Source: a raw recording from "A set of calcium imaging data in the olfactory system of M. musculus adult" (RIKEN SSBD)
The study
In vivo two-photon GCaMP imaging of sensory neuron cell bodies, their axon terminals in olfactory bulb glomeruli, and mitral/tufted (M/T) cells, comparing activity during nasal airflow and during odors at several dilutions.

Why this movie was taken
It is one of a series of odor trials. A living, tracheotomized mouse was given ethyl hexanoate at 1:100 (dilution inferred from the file name) under artificial sniffing, one cycle per 0.6 s (inferred). GCaMP3, brighter when calcium rises, is imaged in the olfactory bulb, probably in M/T dendrites within glomeruli (inferred). Both panels show the same 509 x 509 µm field, 1.99 µm per pixel. Left: fluorescence in gray. Right: dF/F against the mean of 48-53 s; black no change, red +30%, yellow +80%, white +150% or more, blue -25%, cyan -50%. The 88 frames, 0.429 s apart (3-frame running mean), cover 39.9-77.3 s of an 81 s recording. Stimulus times were not recorded; onset near 55 s is inferred. There is no motion or bleaching correction, so movement or focus shifts can mimic signal changes. Individual sniffs are not resolved; flicker or banding may be aliasing.

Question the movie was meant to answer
Does fluorescence change around the presumed odor period, and if so where, when, in which direction and for how long?

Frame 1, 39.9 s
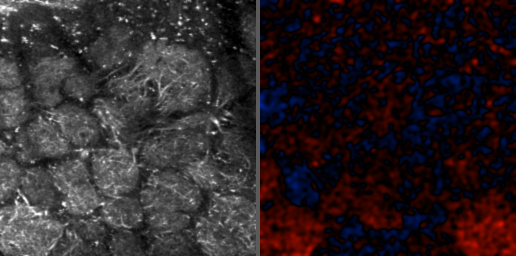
The olfactory bulb's glomerular layer is the first relay for smell. Sensory axons carrying the same odorant receptor converge on one glomerulus and release glutamate onto the apical tufts of its mitral and tufted cells, which carry the signal to the cortex, while local periglomerular and short-axon cells adjust the gain. Here roughly twenty glomeruli pack together as rounded neuropil, separated by dim gaps where unlabelled juxtaglomerular cell bodies probably lie. Bright processes fan into several of them, most clearly the large one in the upper half of the tissue, and are probably mitral/tufted dendrites branching into tufts. Tracheotomy separates breathing from nasal airflow, so artificial sniffs control delivery. Airflow itself also drives sensory neurons and helps set the bulb's basal activity, to a different degree in each glomerulus [PMC13116878], so the trial asks what the ester adds to that background.

The odor presumably has not arrived. Most glomeruli sit near their 48-53 s level, with only speckled noise. However, two large glomeruli at separate corners are raised by roughly 10%, while a smaller one beside the lower-left one is slightly lower. Because these differences follow glomerular outlines, they probably reflect calcium activity. The same two corners are also raised at this moment in two repeat trials, which suggests sniff-driven activity caught at one phase rather than chance firing. The reference period is therefore not a silent baseline.

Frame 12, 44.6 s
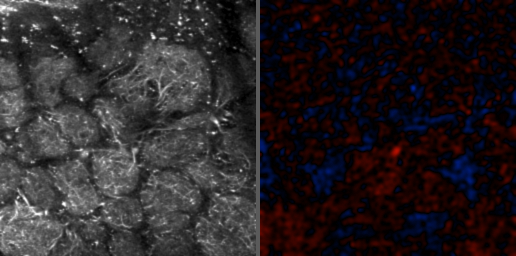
The bulb still appears to be idling before the presumed odor, with individual glomeruli drifting up and down on their own schedules. The two large corner glomeruli lost most of their excess signal within about a second and then recovered only weakly and intermittently, so their earlier elevation was a passing state, perhaps one phase of sniff-driven activity. An elongated glomerulus in the lower left rose by about 8% near 41 s and was back at reference by 43-44 s. A wedge-shaped patch of neuropil on the right went from slightly raised to about 5% lower from about 43 s, while a small glomerulus at the lower edge has been at or below reference since about 41.2 s, with its low near 41.6 s.

Because neighbors move in opposite directions, a field-wide focus shift is a poor explanation. Each glomerulus probably reflects its own balance of airflow-driven or spontaneous input and local inhibition, though sniff aliasing may add to the briefer swings. The compact bright spot beside an upright process could be slight displacement. These changes, mostly within about 10%, set the background that any odor response must exceed.

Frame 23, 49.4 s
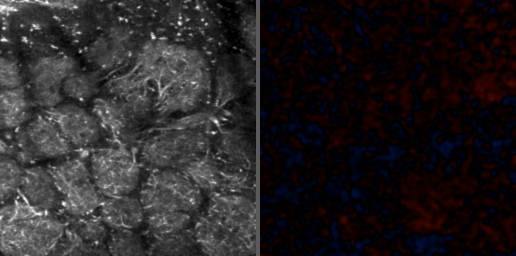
Before the presumed odor, one small glomerulus at the lower edge passes through a distinct lull and comes out of it, while the rest of the bulb stays near its idling level. After returning close to reference around 44 s, it sinks to about 12% below at 46.8-47.6 s, roughly 15% at its core, eases by 48.5 s, and by 49.4 s shows a slight excess of about 4%. A dip this long implies tonic calcium activity that can be withdrawn, probably through weaker airflow-driven input or stronger periglomerular inhibition. The adjoining larger glomerulus shows no comparable dip, which favors local activity over a focus shift, though very local movement is possible.

The right-hand wedge and the elongated lower-left glomerulus have also stayed near reference. A faint rise shared by several lower glomeruli at 45.5 s fades by 46.3 s, so it could be sniff aliasing or slight movement. Some of the present quiet is built in, because the 48-53 s reference period has begun. Nothing yet resembles an odor response.

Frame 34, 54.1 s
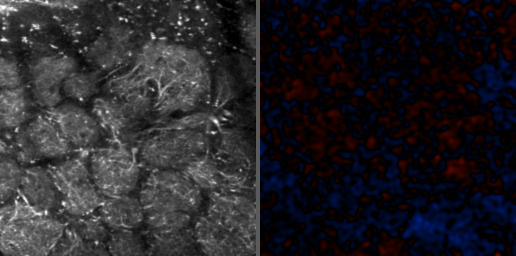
The bulb still shows no odor response, but the small lower-edge glomerulus keeps swinging. After its earlier lull it climbs to about 10% above reference at 50.2 s, stays raised at 51.1 s, then falls to about 11% below by 53.2 s; at 54.1 s it remains low, though less sharply. The lull described earlier therefore looks like one phase of a slow fluctuation, with troughs about 6 s apart, rather than a single withdrawal of activity. It swings in two repeat trials too, but at other moments, so it is not tied to the trial's timing; waxing and waning drive or local inhibition is more likely, though one repeat cannot establish a rhythm.

A faster ripple runs through the two lower corner glomeruli, the central round one and the elongated one to its left. It recurs about every 1.5 s, the interval expected when activity locked to 0.6 s sniffs is sampled at this frame rate, and it is much weaker in most other glomeruli. The same four ripple in both repeats, so airflow alone is probably driving these glomeruli. The brief central dip at 52.4 s, which reverses by 53.2 s, belongs to the round one and fits this. The reference period averages these swings, so it is not a resting level.

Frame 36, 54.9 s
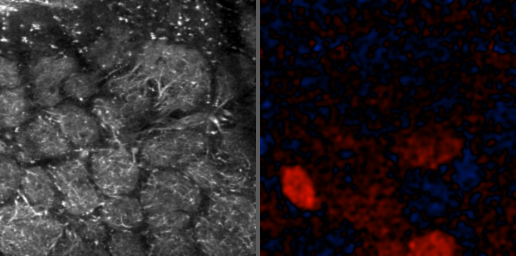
The odor response has probably begun: separated glomeruli switch on together while most of their neighbors stay near reference. Between 54.5 and 54.9 s, a small oval glomerulus in the lower left rises to about 20%, one at the lower edge to about 16%, and the oval one beneath the dendrite bundle more weakly, to about 7%. Each signal fills its glomerulus and stops near its border, as expected if ethyl hexanoate activates particular receptor types, whose axons release glutamate onto the mitral/tufted tufts there.

The two larger rises exceed every whole-glomerulus swing of the preceding 14 s, and the same three glomeruli lead in two repeat trials, which sets them apart from the background. Frame averaging spreads each change into the frame before it, so the true onset is probably just after 54.9 s. Parts of a frame are also sampled at different times, so small timing differences between glomeruli are not resolved. The small, previously fluctuating glomerulus, just above the lower-edge responder, returns toward reference. Weak diffuse gains between glomeruli could be spread-out input, out-of-focus fluorescence or aliasing. The large upper glomerulus hardly changes, arguing against a field-wide focus shift.

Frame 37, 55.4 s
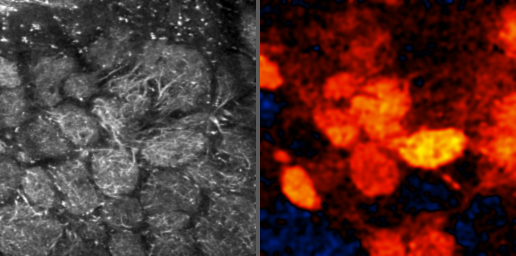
The odor response is now spreading across the bulb, with many glomeruli joining within one frame. The oval glomerulus beneath the dendrite bundle jumps from a faint rise to roughly 60-65%, overtaking the early lower-left responder at about 45%. A central cluster, the round glomerulus below it and glomeruli at both side edges reach roughly 30-45%. At 1:100, the ester probably engages lower-affinity receptors as well as its best-tuned ones, so sensory axons drive many mitral/tufted tufts, each to a different degree. Frame averaging blurs this rise.

The strong central signal stops abruptly within the dendrite fan, while the neuropil beyond stays near reference, so what looked like one large upper glomerulus probably includes a separate unit. A thin streak beneath the oval is probably a dendrite of an active cell.

The large lower-left corner glomerulus and a left-edge one fall about 5% below reference, possibly through reduced sensory drive or interglomerular inhibition. The corner dips at the same moment in two repeat trials, so chance drift is unlikely. Opposite signs in neighbors argue against a shared focus shift.

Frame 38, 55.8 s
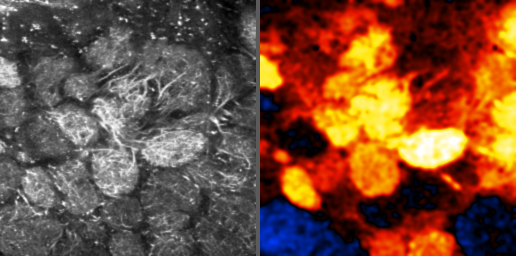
The odor response is still climbing steeply while suppression deepens in one large glomerulus. The oval glomerulus doubles its rise, to about 130%, and is now plainly brighter in raw GCaMP3. The central cluster reaches roughly 90%, and the glomerulus above it jumps from a weak signal to about 70%, a late recruit. The early lower-left responder gains less, from about 45% to 70%, so starting first did not mean responding most; receptor affinity and local inhibition probably set each slope.

The weakly responding neuropil inside the dendrite fan now contains thin streaks near 30%, probably dendrites of active mitral/tufted cells crossing it.

The lower-left corner glomerulus falls to about 13% below reference, nearer 20% in places; the lower-right one dips by only a few percent. Because the lower-left drop fills one glomerulus as neighbors rise, and recurs in two repeat trials, it is very probably odor-evoked. The ester may be cutting the airflow-driven sensory input that this glomerulus seemed to receive: in other mouse bulbs, suppressed mitral/tufted calcium is nearly always accompanied by reduced glutamate onto the tufts [PMC8059884]. Interglomerular inhibition remains possible, since calcium alone cannot separate the two.

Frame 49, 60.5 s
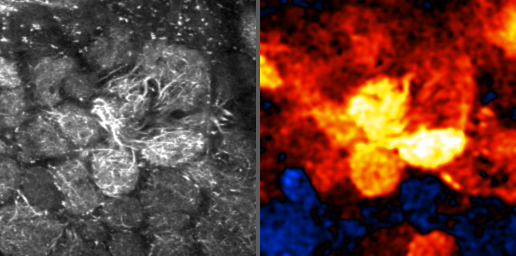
The odor response has peaked and is now splitting into different time courses. By 56.7 s the central cluster and the glomerulus above it join the oval one near or beyond the +150% display limit. The early lower-left responder has already halved by then, crosses reference at about 57.5 s and settles about 10% below. Part of the right-edge neuropil collapses between 56.7 and 57.5 s, from about 120% to 30%, while the glomerulus above the cluster stays high until 58.0 s, then fades to roughly 25-30%.

The oval, the cluster and the round glomerulus below remain strongly active, so these staggered declines do not fit one common odor offset. They repeat almost exactly in two further trials, so they belong to each glomerulus. Receptor adaptation, depolarization block of strongly driven sensory neurons, or inhibition of their terminals and the tufts could each truncate a response; in other mouse bulbs, glutamate input to the tufts itself often adapts more steeply at higher odor concentration [PMC8059884]. The undershoot favors active inhibition or loss of airflow drive.

Suppression persists in the lower-left corner and, after a brief rise, appears weakly beneath the oval at about 5%. Meanwhile the dendrite-fan neuropil and a dim left glomerulus, which rose with the others by about 57 s, hold at about 25%, so weak or indirect excitation can outlast some strong responses.

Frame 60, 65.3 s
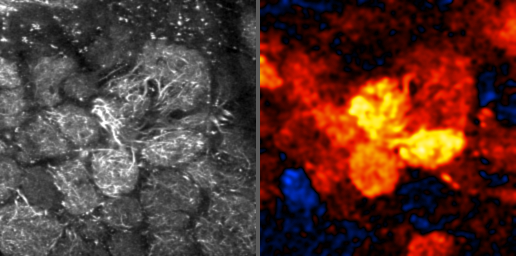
The odor-evoked pattern is now relaxing slowly, with excitation and much of the suppression fading together. The oval glomerulus slides smoothly from about 125% to 80-85%, the central cluster loses less, and the round one eases from nearly 60% to about 45%. The thin streak beneath the oval weakens in parallel, which supports a dendrite of an active cell. The early responder's signal fell by nearly 60 points in 1.3 s, so indicator decay cannot account for this gradual decline; mitral/tufted tufts are probably still being driven, by odor that is still present and by adapting sensory input.

The lower-left corner glomerulus recovers from about 10% below reference to about 3%, and the weak dip beneath the oval shallows. Such easing would fit inhibition that tracks its neighbors' activity, or airflow-driven input that is returning as sensory neurons adapt. The early lower-left responder, however, stays about 12% below reference, so its undershoot probably has a partly separate, longer-lasting cause. The glomerulus above the cluster completes its decline to near reference, whereas the dendrite-fan neuropil and lower-edge responder hold at about 20-35%, arguing against uniform bleaching.

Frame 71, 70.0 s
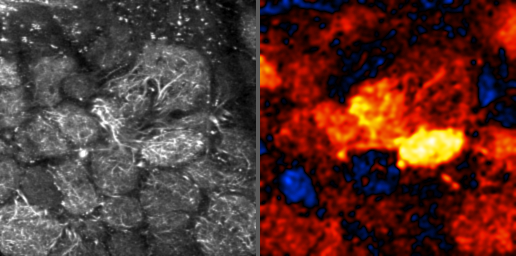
The odor has probably just ended: many glomeruli change course together at about 67-68 s, roughly 12 s after onset. The round glomerulus drops from about 45% above reference to about 5% below within some 1.5 s, and the lower-edge responder fades too. Sensory drive to their mitral/tufted tufts has probably been withdrawn, with inhibition or reduced airflow drive producing the slight undershoot. Both lower corner glomeruli instead rise to about 20%. In the lower-left one this fits release from odor-evoked suppression, but the lower-right one was hardly suppressed, so a true off response or stronger airflow drive may contribute.

The oval glomerulus rebounds from about 70% to 95%, while the central cluster only declines gradually. The upper-right corner dips to about 15% and turns up again, and a right-side glomerulus climbs from 20% to 40%. Lost inhibition could unmask persistent excitation, through residual odor or an off response. Yet the weak dip beneath the oval disappears by 70.0 s, so suppression there does not simply track the oval's activity.

A bright spot and the thin process reaching it, above the round glomerulus, also brighten, perhaps a juxtaglomerular cell and its dendrite; a few such cells are known to fire at odor offset [PMC3578271]. A slow drift, reaching about half a micrometer, begins here and may exaggerate the spot, but the same glomerular reversals occur in two repeat trials with less drift, so movement is not the main cause.

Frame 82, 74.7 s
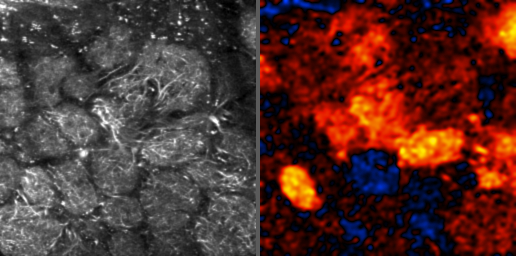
The bulb is now in a staggered aftermath of the odor, and the early lower-left responder reactivates strongly. Its tufts climb from about 12% below reference to near it at 70.9 s, then to about 25% at 71.7 s and 50-59% by 73-74.7 s, approaching but not exceeding their first response of about 70%, and plainly brightening raw GCaMP3. It is not alone: a small right-side glomerulus that had passed 100% and then fallen to reference climbs back to about 45%, and the glomerulus above the cluster, the late recruit, returns from near zero to about 25%. The upper-right corner rises again to about 60%.

Because these glomeruli responded and then shut down while others stayed on, falling odor may be releasing their sensory neurons from depolarization block; such silencing has been shown directly in sensory neurons lacking olfactory marker protein [PMC7198493], so here it is a guess. Lifted inhibition followed by rebound is an alternative. Neighbors of the early responder stay near reference, and the second rise recurs on the same schedule in two repeat trials, which argues against a focus shift.

The oval falls from about 95% to 50-55%, and the central cluster declines more gently, so the oval's rebound was transient. The round glomerulus stays about 5% below, so recovery is glomerulus-specific. The lower-left corner settles back toward reference, so its release was brief.

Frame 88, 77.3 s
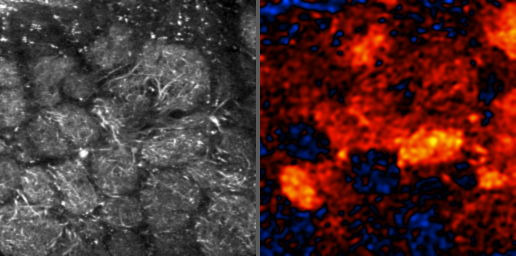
The bulb is winding down from the odor without returning to its starting state, each glomerulus still on its own schedule. The early lower-left responder's second activation passes its peak, easing from nearly 60% to about 45%, so it behaves as a transient post-odor rebound. The oval slides to about 46%, and the central cluster from about 35% to 26% by 76.9 s, still raised some 10 s after the presumed offset. The round glomerulus emptied within about 1.5 s, so slow indicator decay cannot explain this; residual odor or persistent local excitation probably still drives those mitral/tufted tufts. The round glomerulus wavers about 2-8% below reference, while the glomerulus above the cluster reaches about 34% at 76 s before easing below 30%, so decline is not uniform.

Between 76.9 and 77.3 s the cluster drops faster, to about 17%, and the early responder's elongated neighbor rises by about 10 points. The cluster's drop recurs in two repeat trials, so it is probably real; the neighbor belongs to the glomeruli that ripple with the sniffs, so its rise may be one sampled sniff phase. Slow drift has also slightly changed the raw texture, and one frame cannot establish new activity.

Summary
In the olfactory bulb, sensory axons sharing a receptor drive the mitral/tufted tufts of one glomerulus, while local interneurons adjust the gain between glomeruli. Before the presumed odor (39.9-54.1 s), glomeruli drifted independently, mostly within about 10%, and four of them rippled as expected from sniff-locked airflow, so they were not silent. At about 55 s separated glomeruli switched on almost together. By 55.8 s the oval one reached about 130%, the central cluster followed, and the lower-left corner glomerulus fell about 13% below reference. After about 56.7 s responses diverged: the early lower-left responder dropped below reference by 57.5 s, while the oval, cluster and round glomerulus stayed active, relaxing slowly through 65.3 s. At 67-68 s, probably odor offset, the round glomerulus fell just below reference, both lower corners rose to about 20% and the oval rebounded to 95%. The early responder then reactivated to nearly 60% at 73-74.7 s, and several other glomeruli that had shut down came back. At 77.3 s the oval and several others remained raised. Receptor affinity, adaptation, and changes in sensory drive or inhibition probably shaped these differences.

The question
The movie answers clearly that fluorescence changes, where, in which direction and for how long, but only partly why. Onset near 55 s matches the inferred time; 54.1 s versus 55.8 s shows it best. Increases are strongest in the oval glomerulus and central cluster, with the clearest decrease in the lower-left corner; the lower-right one barely dips. Durations range from about 2.5 s (early lower-left responder, first response) to about 12 s (round glomerulus) to beyond 77.3 s (oval). Two repeat trials show nearly the same time course in these main glomeruli, which argues strongly against movement as the main cause, although a slow drift of about half a micrometer follows 67 s here. Without stimulus times or a no-odor trial, odor causation and offset remain inferred, and small changes are uncertain.

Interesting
1. The early lower-left responder goes on, off, then on again after presumed offset (55.8, 65.3, 74.7 s), slightly less strongly the second time. The glomerulus above the cluster and a small right-side one follow the same course. Their sensory neurons may enter depolarization block, or inhibition may be followed by rebound. The sequence is clear and repeats in two other trials; the mechanism is uncertain. Imaging axon terminals across dilutions, with and without GABA blockers, would separate these.

2. Suppression is glomerulus-specific: the lower-left corner falls at 55.8 s and overshoots at 68-70 s. This glomerulus also ripples as if driven by sniffs, so the ester may reduce airflow-driven input. Elsewhere, suppressed mitral/tufted calcium nearly always comes with less glutamate input [PMC8059884], which favors this over interglomerular inhibition of the tufts. I am confident of the suppression, less so of its cause. Stopping airflow, then blocking GABA receptors, while imaging terminals and tufts would test both.

3. A small lower-edge glomerulus swings by about 10% before odor, with troughs about 6 s apart (the second still visible at 54.1 s). It swings at other moments in repeat trials, so it is not locked to the protocol. This could be slow network or airflow-linked activity; confidence in a rhythm is low from two troughs. Longer, faster, motion-corrected recordings with varied sniff rates could exclude aliasing and movement.

